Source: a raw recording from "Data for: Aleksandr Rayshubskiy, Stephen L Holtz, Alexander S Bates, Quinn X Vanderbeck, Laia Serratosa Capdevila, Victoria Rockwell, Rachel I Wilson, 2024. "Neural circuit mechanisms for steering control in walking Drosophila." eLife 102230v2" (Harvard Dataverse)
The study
The authors study steering circuits in walking Drosophila. This part of the archive holds 177 two-photon imaging trials of the central complex, from four experimental and four control flies. Labels suggest GCaMP6f in E-PG compass neurons and pump puffs (presumably ATP) meant to activate P-EN1 neurons through the ATP-gated channel P2X2.

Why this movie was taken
It is one control trial, inferred to carry P2X2 without a P-EN1 driver. The living fly is inferred to be tethered on a ball; walking is not shown. Top: green is inferred GCaMP6f, magenta the red detector (source unknown). Bottom: green dF/F of the same field, black-red-yellow-white for 0 to 1.0, relative to each pixel's 20th percentile. 250 frames, 0.2420 s each, 0 to 60.5 s. Inferred puffs at 4.8, 16.3, 22.7, 28.9, 35.2, 42.0, 48.8 and 56.4 s; substance, dose and site unrecorded. Each frame averages 3 volumes of 16 planes, so depths overlap. Smoothed, not motion corrected: brain movement can change dF/F, and in dim recordings scattered mottling is mostly noise. The neuropil, orientation and scale are not given.

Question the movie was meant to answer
Without a P-EN1 driver, does the green signal change over the trial or around the puffs, and if so where and when?

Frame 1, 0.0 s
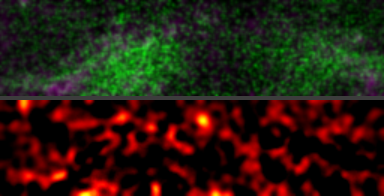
E-PG neurons are the fly's compass cells. In other work their dendrites tile the ellipsoid body, where one local bump of activity tracks heading, and their axons carry it to the protocerebral bridge, where it appears as two bumps, one on each side [PMC5440168]. There they drive P-EN neurons, whose shifted projections back to the ellipsoid body push the bump round as the fly turns. ATP puffed onto P-EN1 cells expressing P2X2 would open this cation channel, depolarize them and so move the bump. This control presumably carries P2X2 with no driver to express it, so a puff should lack its main target. Any change time-locked to it would point to leaky expression, a mechanical or direct ATP effect, or brain movement, while spontaneous turning could shift E-PG activity at any time.

Now, before the first inferred puff, GCaMP6f fills two broad regions separated by a dim gap. They are probably two flanks of the ellipsoid body seen obliquely: in another control fly the same view closes into a ring that carries a single patch. The brighter flank is about 2.9 times the other. In a second recording of this fly that ratio averaged about 3.3 with a bump on this flank and about 1.2 once the bump had left, so a bump probably already stands here. dF/F, scaled to this trial's own low, would hide a standing bump; its spots look like noise.

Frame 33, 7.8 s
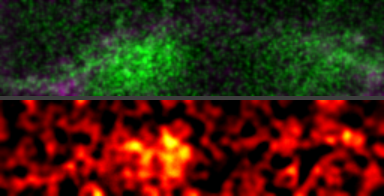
The E-PG arbors of the brighter flank now show a coherent GCaMP6f rise, to about 28% above their baseline. Neighbouring dF/F spots merge into one patch beside the dim gap and the raw signal brightens there too, so a bump already standing on this flank has probably strengthened. The opposite flank rises by only about 6%.

The flank does not climb steadily. It dimmed at 1.2 s and stayed low to 2.2 s, rose by 3.9 s with its strongest signal at the lower, outer margin, fell to about 23% below baseline at 5.1 s, stayed near or below baseline to 6.6 s and then recovered. The fall began by 4.4 to 4.6 s, before the 4.8 s puff, and a similar low preceded any puff, so it was not started by the puff.

Spontaneous E-PG activity, perhaps a bump that changes strength or shifts a little as the fly turns, could produce these swings. Brain movement is a weaker rival: the tissue shifts sideways by only a small fraction of the flank's width, too little to change its signal by more than a few percent, and the opposite flank does not follow. A change in depth cannot be ruled out, and walking is not shown.

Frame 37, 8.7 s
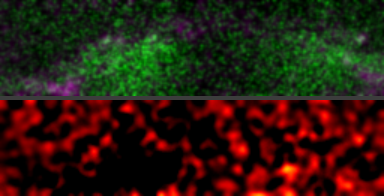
The GCaMP6f rise in the E-PG arbors of the brighter flank lasts about another 0.7 s and then collapses within a single frame. From 8.0 to 8.5 s the patch narrows but stays coherent; by 8.7 s the flank goes from about 26% above its baseline to 15% below, while the opposite flank hardly changes. Even then the bright flank stays about twice as bright as the other, so the bump has probably weakened rather than left.

A loss this abrupt is fast but possible for calcium. Counted from the level this flank shows when no bump is on it, it needs a decay rate of roughly 3 to 4 per second, within the 1 to 5 per second reported for GCaMP6-type indicators at 20 °C [PMC5138832]. Brain movement is less likely: the brain shifts very little between these frames, the red-detector landmarks change no more than they usually do from frame to frame, and the loss fills the flank instead of following an edge. A brief change of depth remains possible.

No puff falls in this interval, so E-PG activity here can drop steeply without one, which further weakens any reading of the 5.1 s low as a puff response.

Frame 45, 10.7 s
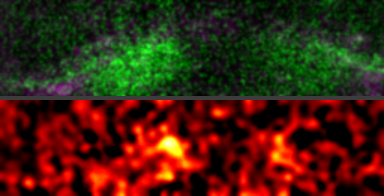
The E-PG arbors of the brighter flank swing up and down twice with no puff, so this GCaMP6f signal is unstable on its own. It rebounds from below baseline at 8.7 s to a compact patch about 36% above baseline one frame later, is nearly gone by 9.2 s and stays low in the interior through 10.2 s. It then rebuilds from 10.4 to 10.7 s at nearly the same site, as the raw neuropil brightens. The opposite flank reaches only about 8%.

The one-frame rebound at 9.0 s is no slower than the drop before it. GCaMP6f can rise that fast, and the brain moves less than it would need to, so brief E-PG activity is the simpler reading. At 9.7 to 10.0 s the interior is at baseline while the lower, outer margin stands 40 to 50% above its own. The most active E-PG wedge may therefore move a short way along this flank and back, although margin and interior could also simply vary in strength separately.

The slower second rise suits calcium building up as the bump strengthens here, but no bump travels to the opposite flank.

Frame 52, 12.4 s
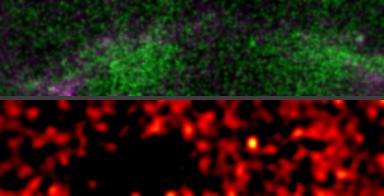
The E-PG arbors of the brighter flank go through another rise and fall with no puff. The GCaMP6f patch persists at 10.9 s, is gone at 11.2 s, and is still low at 11.7 s. One frame later it returns at almost the same site, broader and about 34% above baseline, and it holds at 12.1 s. By 12.4 s nearly the whole flank is about 24% below its baseline. The opposite flank does not rise in exchange: it goes from about 7% to baseline.

This is therefore not a handover of activity between the two flanks. At its lowest the bright flank is still about 1.7 times the other, so the bump has probably weakened greatly without leaving. Lost in one frame, the signal is falling about as fast as GCaMP6f can, so a brief change of depth may add to it. A sideways shift does not explain it: the brain hardly moves between these two frames and the loss covers the interior and inner edge alike.

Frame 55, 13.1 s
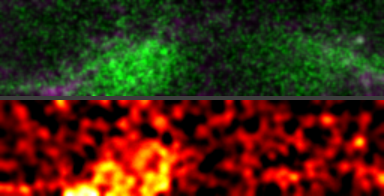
The E-PG arbors of the brighter flank recover from the collapse, again with no puff. Their GCaMP6f signal stays about 24% below baseline through 12.6 s, is slightly above it at 12.9 s, and by 13.1 s stands about 36% above it across most of the flank. Raw brightness climbs in step, so this is not just dF/F noise. The opposite flank stays within a few percent of where it was.

A climb over about half a second is compatible with calcium building up as E-PG neurons become more active and the bump regains strength. The strongest dF/F lies along the lower, outer margin, with another strong area on the inner side, which suggests that wedges at both ends of the flank are recruited together.

The brain does shift by a small amount as the signal recovers, and the fly may be moving at this moment. That shift is far too small to produce the rise, which is unchanged when it is corrected, and the red-detector signal along the outer band stays steady. No bump travels between the flanks.

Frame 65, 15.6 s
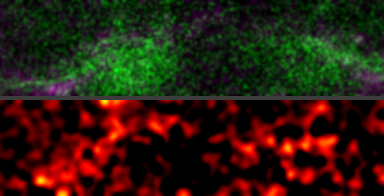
The E-PG arbors of the brighter flank hold their high GCaMP6f state for over a second, then lose it before the next inferred puff. The signal stays 25 to 36% above baseline from 13.1 to 14.3 s, and strongest, up to about 70%, along the lower, outer margin. It is largely gone by 14.8 s, returns weakly at 15.3 s, and by 15.6 s the interior and inner edge are below baseline.

This plateau and its fall over about half a second suit E-PG firing that is sustained and then stops while calcium clears. Signal outlasts it in a thin process running out from the flank's outer side, and at 14.1 s a small structure in the dim tissue above brightens. Both are probably neurites or cell bodies of E-PG cells, in which calcium would clear more slowly than in fine arbors. The opposite flank stays nearly flat, so it gives no sign of the whole brain changing depth.

Because the bright flank is already low before the 16.3 s puff, a rise afterwards could simply be another spontaneous recovery.

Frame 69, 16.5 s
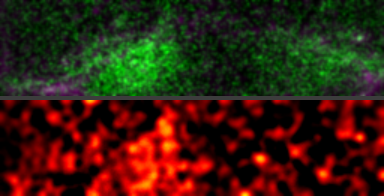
The E-PG arbors of the brighter flank recover before the 16.3 s puff, so this puff does not start the rise. Their interior is still mostly low at 15.8 s. One frame later, GCaMP6f forms a compact patch in the upper, inner part of the flank, where raw brightness also climbs. The lead is only about one frame and puff times are inferred, but similar rebounds have occurred with no puff nearby.

At 16.3 s the patch is still strong, while neighbouring arbor on its outer, lower side is below baseline. By 16.5 s it is weaker at its peak and spread more broadly through the interior, so the flank as a whole has lost little. Because the inner and outer parts change in opposite directions, the bump may have shifted a short way toward the gap and then broadened. The small movement of the brain in these frames is too slight to account for it. The opposite flank stays within a few percent of its baseline.

Nothing here yet separates a puff response from the ongoing swings; the next second would have to show something new.

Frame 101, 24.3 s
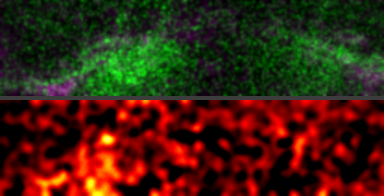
The E-PG arbors of the brighter flank keep changing in strength and in which part is strongest, and neither the 16.3 s nor the 22.7 s puff is followed by a distinct rise. After the first puff the flank drifts between about 10 and 25% above baseline. Its largest rise in this interval, about 40%, comes at 18.7 s as a compact patch in the upper, inner part. The strongest signal then lies at the lower, outer margin at 20.2 s, fills the interior again from 20.7 to 21.6 s, and falls to near baseline at 21.9 s. That fall comes about 0.8 s before the second puff, and the interior is still low at 23.3 s. By 24.1 to 24.3 s the signal is mainly outer.

A bump that shifts back and forth over a short stretch of the ellipsoid body as the fly makes small turns could change sites this way. A single bump on one flank needs no matching patch on the other, and the opposite flank stays nearly flat. The brain's small shifts do not track these changes well.

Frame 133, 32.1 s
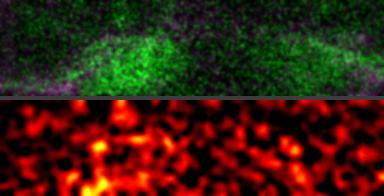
The E-PG arbors of the brighter flank reach their strongest GCaMP6f signal of this interval at 27.0 to 27.2 s, almost 2 s before the 28.9 s puff, so the puff cannot have caused it. The flank stands about 47% above baseline while raw brightness climbs, and it stays high through 27.9 s. The lower, outer margin peaks a little later, at about 78% at 27.5 s, together with the thin process leaving it and a small structure above. This fits a burst of E-PG activity spreading outward. The brain shifts noticeably during the burst, yet the flank's signal persists through the shift, so movement did not create it.

By 28.4 s, still before the puff, the interior is at baseline while the outer process stays raised. As it weakens the opposite flank rises by about 11%, small but among its largest changes so far.

About 0.5 s after the puff the flank is modestly raised, little changed from before. It falls to 18% below baseline only at 30.9 s and recovers at 31.6 s, with the lower, outer margin strong again at 32.1 s. A low two seconds late, like the puff-free ones at 8.7 and 12.4 s, is weak evidence for a puff effect.

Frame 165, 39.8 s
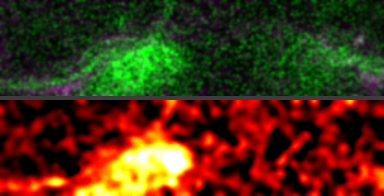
The E-PG arbors of the brighter flank produce two bursts of equal size in this interval, and neither is timed to the 35.2 s puff. GCaMP6f climbs from 21% below baseline at 32.8 s to about 68% above it at 34.0 s, stays high to 34.5 s and is back at baseline by 35.0 to 35.2 s, so this burst ends before the puff. The second reaches about 67% at 39.8 s, some 4.6 s after the puff and 2 s before the next. Direct ATP gating of P2X2 should act much sooner, so both are more likely spontaneous.

As the first burst fades, the interior falls to baseline while the lower, outer margin stays raised. The margin then jumps to about 83% at 35.7 s, some 0.5 s after the puff. The timing allows a response, but the margin was already raised and reached about 70% earlier with no puff. At 36.7 s the flank is 13% below baseline, and recovery is partial at 38.6 s.

Both bursts fill the flank in place, and the opposite flank and red landmarks do not follow. The brain shifts slightly up to a second before each peak and is settling as the signal peaks. The fly may have started to move just before its E-PG bump strengthened.

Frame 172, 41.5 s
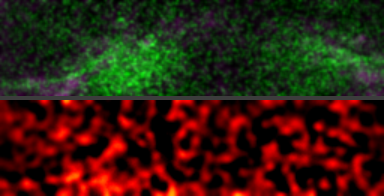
The E-PG arbors of the brighter flank lose their large GCaMP6f rise over about 1.7 s, and the decline is complete before the 42.0 s puff, so that puff cannot have caused it. Most of the loss comes in the first second: the flank falls from about 67% above baseline at 39.8 s to 45% at 40.1 s, 38% at 40.3 s and 11% at 40.6 s. A weak, patchy remainder returns to about 24% by 41.1 s and has gone by 41.5 s.

The inner edge empties by 41.1 s while the lower, outer arbor stays about 35% above baseline to 41.5 s. A fast fall followed by a slower tail suits E-PG firing that stops while calcium clears and GCaMP6f releases it, with the outer part of the bump lasting longest. The brain shifts little after the first half second and the opposite flank stays within a few percent of baseline, so movement is unlikely to set this time course. No bump is seen moving across the dim gap.

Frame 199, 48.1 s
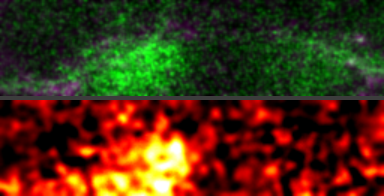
The E-PG arbors of the brighter flank rise soon after the 42.0 s puff, fall back, and then burst strongly before the next one. GCaMP6f goes from 7% below baseline at 42.0 s to about 16% above it one frame later, and reaches a compact patch of 35% at 43.0 s, strongest at the inner edge. The opposite flank rises by about 10% just before that peak. The timing allows a response, but the rise is half the size of the puff-free bursts and earlier puffs had no consistent sequel, so it may equally be another spontaneous swing. It has gone by 43.5 s.

A second swing reaches 28% at 44.2 s. From 44.7 to 47.1 s the flank then stays close to its baseline, between 8% below and 13% above. The brain jumps farther at about 45.2 s than at almost any other time, yet the flank hardly changes, which argues against brain movement as the source of the large swings.

Between 47.6 and 48.1 s the signal climbs to about 56%, across the lower interior and inner side as raw brightness rises. That begins about 1 s before the 48.8 s puff, which therefore cannot have caused it. The opposite flank shows no matching rise, as expected of a single bump in the ellipsoid body.

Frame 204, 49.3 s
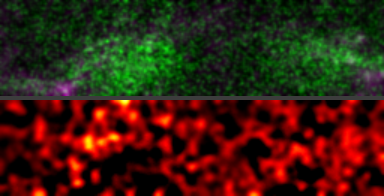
The E-PG arbors of the brighter flank hold their burst for about half a second and then lose it, and the decline begins before the 48.8 s puff. GCaMP6f stands about 52% above baseline at 48.4 s and 45% at 48.6 s, when the inner side has weakened and the lower, outer margin peaks at about 81%. By 48.8 s the flank is down to 33%. The steepest loss comes by 49.1 s, around the time of the puff, and at 49.3 s the interior is at its baseline.

The staged fall, inner side first and outer margin last, suits a bump that slides outward or fades unevenly as E-PG firing stops and calcium clears. The thin process leaving the outer side stays raised until 49.1 s and a small structure in the dim tissue above is bright at 48.6 s, as calcium lingering in E-PG neurites would be. The brain also shifts as the burst ends, but correcting that shift leaves the fall intact. The opposite flank rises by only about 5%.

A puff effect on the final drop cannot be excluded, but equally fast collapses occurred without one.

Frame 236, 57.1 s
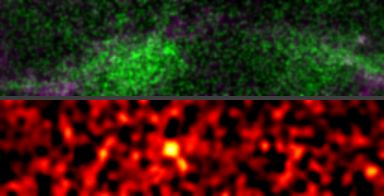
The E-PG arbors of the brighter flank first fall to their deepest low of the trial so far, about 28% below baseline at 49.8 s, 1 s after the 48.8 s puff. For that frame the flank is only about 1.4 times as bright as the other, close to what it shows in another recording of this fly with no bump on it, and the opposite flank rises by about 13% one frame later. The bump has probably faded almost completely, or briefly moved off this flank. The fall began before the puff, so the puff did not start it, though it could have deepened it.

The flank recovers to about 16% at 51.0 s, drops again at 51.3 to 51.8 s with no new puff, and climbs to about 35% at 53.5 to 53.7 s, strongest on the inner side. It is below baseline at 55.4 s and back to 30% at 55.9 s, before the 56.4 s puff, so that puff cannot have started this rise.

The lower, outer margin leads at 52.0 s and 54.7 s and the inner edge at 56.4 s, as if the bump shifts over a short stretch while the fly makes small turns. By 57.1 s, about 0.7 s after the puff, the flank has eased to about 16%, which is no clear response.

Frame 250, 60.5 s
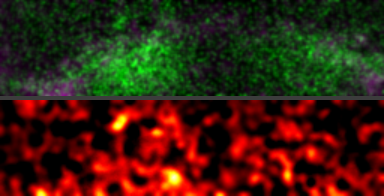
The E-PG arbors of the brighter flank go through more swings in the last 3 s. By 57.6 s, about 1.2 s after the 56.4 s puff, GCaMP6f has dropped within one frame from about 20% above baseline to 16% below, while the opposite flank stays near 6%. The signal then returns, and by 58.3 s the lower, outer margin is about 73% above baseline with the interior only 19% above. The interior dips to 7% below baseline at 58.8 s, partly recovers, rises to about 25% at 60.0 s and is near 15% at 60.5 s.

The 57.6 s low could follow the puff, but drops as deep came elsewhere with no puff nearby. Brain movement may add to the shallower dip at 58.8 s, when the red detector brightens along the flank's upper edge for a frame. The small structure in dim tissue above is bright at 60.3 and 60.5 s, probably an E-PG process or cell body.

Across the trial the bright flank stays brighter than the opposite one, so an E-PG bump probably stood there almost throughout. It fluctuated strongly, never clearly travelled to the other flank, and gave no consistent puff-locked response.

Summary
In other work, E-PG neurons hold the fly's heading as one bump of activity in the ellipsoid body [PMC5440168], and P-EN neurons push it round as the fly turns. A puff should drive P-EN1 cells only if they carry P2X2, which this control presumably does not express.

GCaMP6f fills two regions, probably flanks of the ellipsoid body around its dim centre. The brighter flank was about 2.8 times the other (median), and above the no-bump range of another recording of this fly (average about 1.2, at most 1.5) in all but one frame. An E-PG bump therefore probably stood there almost throughout, hidden by a dF/F baseline taken from the same trial. Its strength swung from about 28% below to 68% above baseline, often within one or two seconds. The largest bursts came at 27.0, 34.0, 39.8 and 48.1 s and the deepest low at 49.8 s. Signal also shifted between the inner edge and the lower, outer margin. The opposite flank varied by only a few percent.

Most swings are probably real E-PG calcium. Sideways brain movement accounts for only about 2%, and neither the opposite flank nor the red landmarks follow. Depth changes are not fully excluded.

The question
The green signal changes strongly over the trial, almost only in the brighter flank, with no consistent response to the eight inferred puffs. In the second after a puff the flank changed by about -8% on average, within the -13 to +14% found when puff times were shifted at random. The four largest bursts all preceded the next puff and came seconds after the last. Lows followed some puffs, but the declines around 4.8 and 48.8 s began before their puffs, and 8.7, 12.4 and 51.5 s show lows without one close before them. A rise at 42.3 to 43.0 s and a jump at the outer margin at 35.7 s followed puffs, without recurring reliably. Rises below about 30 to 40% would be missed by this comparison. In one fly inferred to carry P2X2 in P-EN1 cells, the bump left its place within about 0.5 s of some puffs, which did not happen here; a second such fly showed no clear change, and another control showed falls after seven of eight puffs that did not exceed chance. Walking is unknown and puff times are inferred.

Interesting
1. The bump may have nearly vanished, or moved off, for a moment at 49.8 s: the bright flank fell to about 1.4 times the other, and the opposite flank rose by about 13%. Confidence is low to moderate, since it lasts about a frame and follows a puff by 1 s. Image the whole ring and decode bump position around each puff.

2. A small structure above the bright flank, and the thin process leaving its outer side, brighten with the bump or up to half a second after it. They are probably E-PG neurites or cell bodies in which calcium clears slowly. Confidence is moderate for the link, low for the identity. Trace them in single planes with a calcium-insensitive label.

3. The bursts at 34.0 and 39.8 s came up to a second after small shifts of the brain, as if the fly started moving and its bump then strengthened. Confidence is low to moderate. Align the signal to ball rotation, and repeat with GFP replacing GCaMP6f: swings that persist would be movement.

